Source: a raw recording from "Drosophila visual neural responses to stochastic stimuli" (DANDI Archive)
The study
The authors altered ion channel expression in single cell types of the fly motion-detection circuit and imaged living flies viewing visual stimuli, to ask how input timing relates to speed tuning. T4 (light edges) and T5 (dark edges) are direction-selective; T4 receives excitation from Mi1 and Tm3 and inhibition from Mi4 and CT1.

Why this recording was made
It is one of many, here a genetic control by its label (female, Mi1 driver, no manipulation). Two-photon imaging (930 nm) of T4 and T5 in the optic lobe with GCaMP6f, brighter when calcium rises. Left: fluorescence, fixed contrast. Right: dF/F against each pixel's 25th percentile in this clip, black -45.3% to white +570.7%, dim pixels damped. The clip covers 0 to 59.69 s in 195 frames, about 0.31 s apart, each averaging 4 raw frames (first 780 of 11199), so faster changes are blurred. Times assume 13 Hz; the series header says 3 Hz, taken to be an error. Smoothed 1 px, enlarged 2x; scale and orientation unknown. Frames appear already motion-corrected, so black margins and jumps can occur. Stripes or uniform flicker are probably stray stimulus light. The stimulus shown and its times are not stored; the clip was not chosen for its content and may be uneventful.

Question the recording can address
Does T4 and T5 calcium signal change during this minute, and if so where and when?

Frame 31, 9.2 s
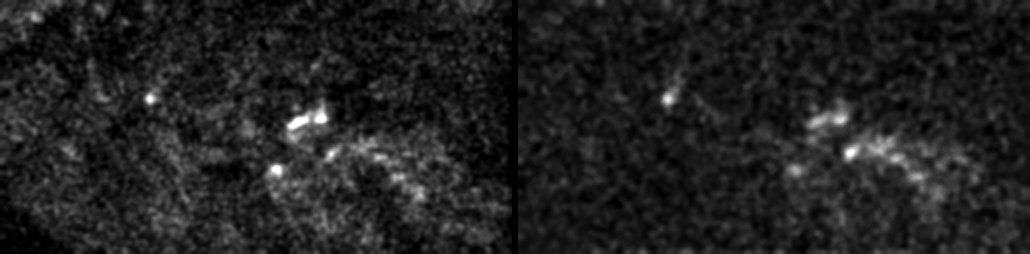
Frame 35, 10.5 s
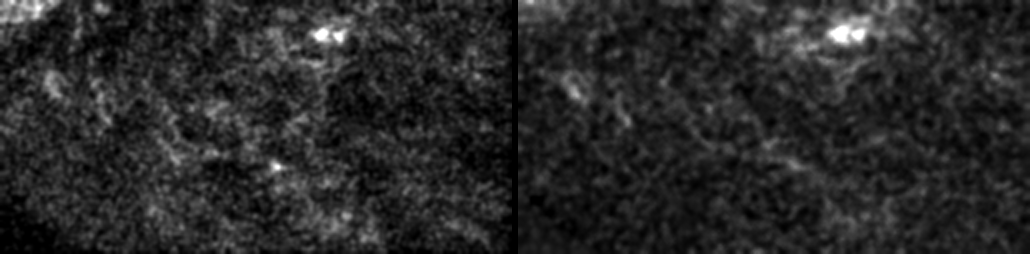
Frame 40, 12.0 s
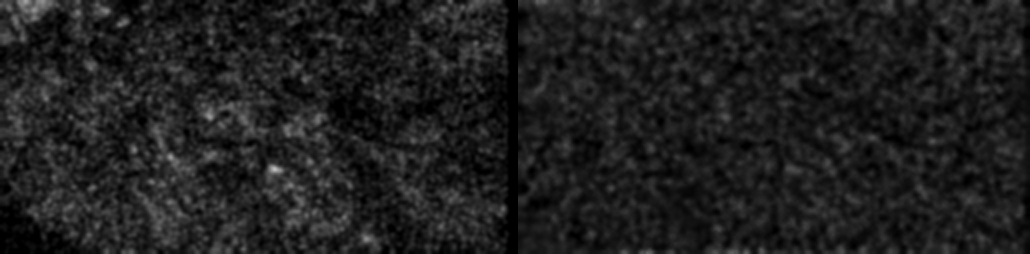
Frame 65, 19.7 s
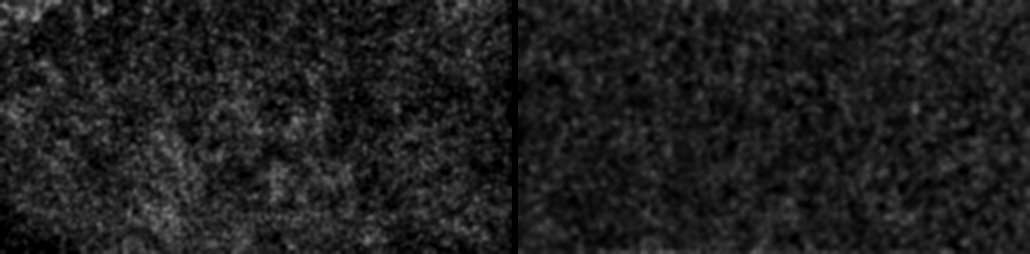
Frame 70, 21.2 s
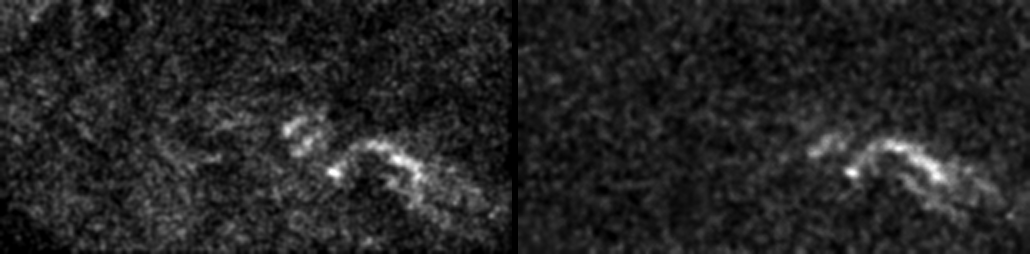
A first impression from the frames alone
A sustained, nearly stationary row follows only the first wave, and its repeat would fall just after the clip ends. The frames show a row of sites active together for over 2 s (12.6 to 15.4 s) with no sweep, starting about 4 s after the first wave began. No similar row follows wave three (silent 24.6 to 29.5 s) or wave five, and wave four is followed only by a faint, brief rise at 39.7 to 40.3 s. Notes treated it as a separate response to an unknown stimulus. Wave six repeats wave one 48 s later, so a stimulus-locked row should return near 60.6 s, just beyond the last frame. It could be cells facing a slow or stopped light edge, a tonic light response, or a spontaneous plateau.

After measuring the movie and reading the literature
One long-lasting oblique glow after a sweeping wave
In one fly of six, a line of nerve processes labelled as motion detectors stayed lit once for about two seconds after a sweeping wave of activity, and the clip ends one second before the moment when a repeat would be expected.

The deciding test could not be run: the clip ends 0.9 s before the row's next expected time, and neither the stimulus log nor the fly's behaviour is stored. What follows concerns one event in one fly.

The first reader's observation holds. From 12.6 to 15.4 s an oblique line of processes brightens together and stays bright, peaking at 132% against a resting spread of 8.8%. Time above half-peak is a median 1.54 s, against 0.62 s in each of five sweeps, and its peak times show almost no spatial order. The left stalk fades last, so the row is nearly stationary. No in-plane shift or specific loss of image structure accompanies it; focus was not measured. Averaging could merge several brief transients into a plateau, but could not create the row.

The pattern is single within the minute: map correlation reaches 0.91 in the row and at most 0.31 outside it. Yet its sites also respond briefly and weakly in the waves, the tails of both OFF epochs are silent, and the second light wave leaves only 16%. Long local responses are not special to this fly: 4 of 5 others have small patches lasting 1.8 s or more, at various epochs. None of the five shows an oblique row like this.

The useful new information is the timetable. Six of six flies share bursts about 12 s apart, background level alternates, clearest in five, and sweep direction in the main fly reverses between pairs of epochs. Its maps repeat best at 48.0 s, though the overall lag is weak in three other flies. Alternating light and dark edges would produce this, but that is inferred. The predicted return at 60.6 s is therefore arithmetically sound.

Brief late activity at 11.4-12.6 s occurs in the same epoch in 5 of 5 other flies and begins to recur in 3. It favours stimulus timing (about 40%), but it is earlier and shorter and may be ordinary sweeps. At the row's sites the repeat of the first wave was weaker than the original (37% against 62%). A one-off event is about as likely (38%). A tonic light response is unlikely, because the row ends long before the bright period does; control T4/T5 hardly respond to full-field flashes in the nearest paper opened (PMC13211874).

The source paper could not be opened. The other papers read describe edge-evoked T4/T5 responses without such a row in the passages read. Cause, cell identity and reproducibility remain untested; raw frames from about 790 and later cycles would test recurrence.

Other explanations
1. One-off event in one or a few cells (spontaneous or movement-linked), about 38%. For: thin oblique path, co-varying neighbours, one sustained row. Against: it falls inside a light epoch (one event, so weak); ends co-vary only at r = 0.26; its sites also respond in stimulus waves. Behaviour not stored.
2. Tonic or full-field light response, about 10%. For: it lies in the first bright period. Against: ends by 15.4-16.6 s while background stays bright to about 22 s; 16% after the second light wave; control T4/T5 hardly respond to full-field flashes in PMC13211874.
3. Artefact of motion, focus, scaling or splicing, about 6%. Against: no in-plane shift at onset; no extra loss of structure correlation; non-row tissue rises only from about 22 to 29%. z-motion not measured.
4. Dark-edge response, about 3%. Against: background is bright or rising; OFF tails silent (-2%, -3%).
5. Another stimulus element, about 3%; not excludable without the log.

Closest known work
Nearest opened: PMC13211874 (passages). Control T4/T5 hardly respond to full-field flashes; blocking C2 or C3 unmasks T4 ON responses, slower-decaying with C3 block. Same: a slow ON response can occur. Differs: this fly is an unmanipulated control and the row is local. What is left as new: only a single unrepeated local event.
PMC10522332 (passages opened): T4/T5 imaging with three screens over 270 degrees, ROIs classed by light against dark edges. Same: the kind of edge epochs inferred here. Differs: no single-trial sustained row in the passages read; it says filters kept stimulus light out, a caution against calling our background stray light.
PMC8769539 (passages opened): ON and OFF edges at 20 deg/s, retinotopic T4/T5 terminals. Differs: trial-averaged, no such row in the passages read.
PMC5582866, PMC5047565, PMC8371135: search openings only, not opened.

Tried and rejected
Tonic light response: tested against the rest of the first bright period and the second, and disfavoured. Motion: tested by integer cross-correlation and structure correlation outside the row, nothing specific found. Uniqueness of long responses: tested with contiguous durations in all six flies and rejected, since 4 of 5 other flies have small patches of 1.8 s or more; an earlier pixel-fraction count had understated this. Script failures in checks (library argument) and 22 (missing file) were redone. Processing: averaging four raw frames cannot create the row, which spans about 10 averaged frames, but it could merge several brief transients into an apparent plateau (the trace dips from 120 to 86 to 102% at frames 46-48). The 25th-percentile baseline enlarges dim sites, but the row is also visible in the fluorescence panel. The excerpt removes the repeat.

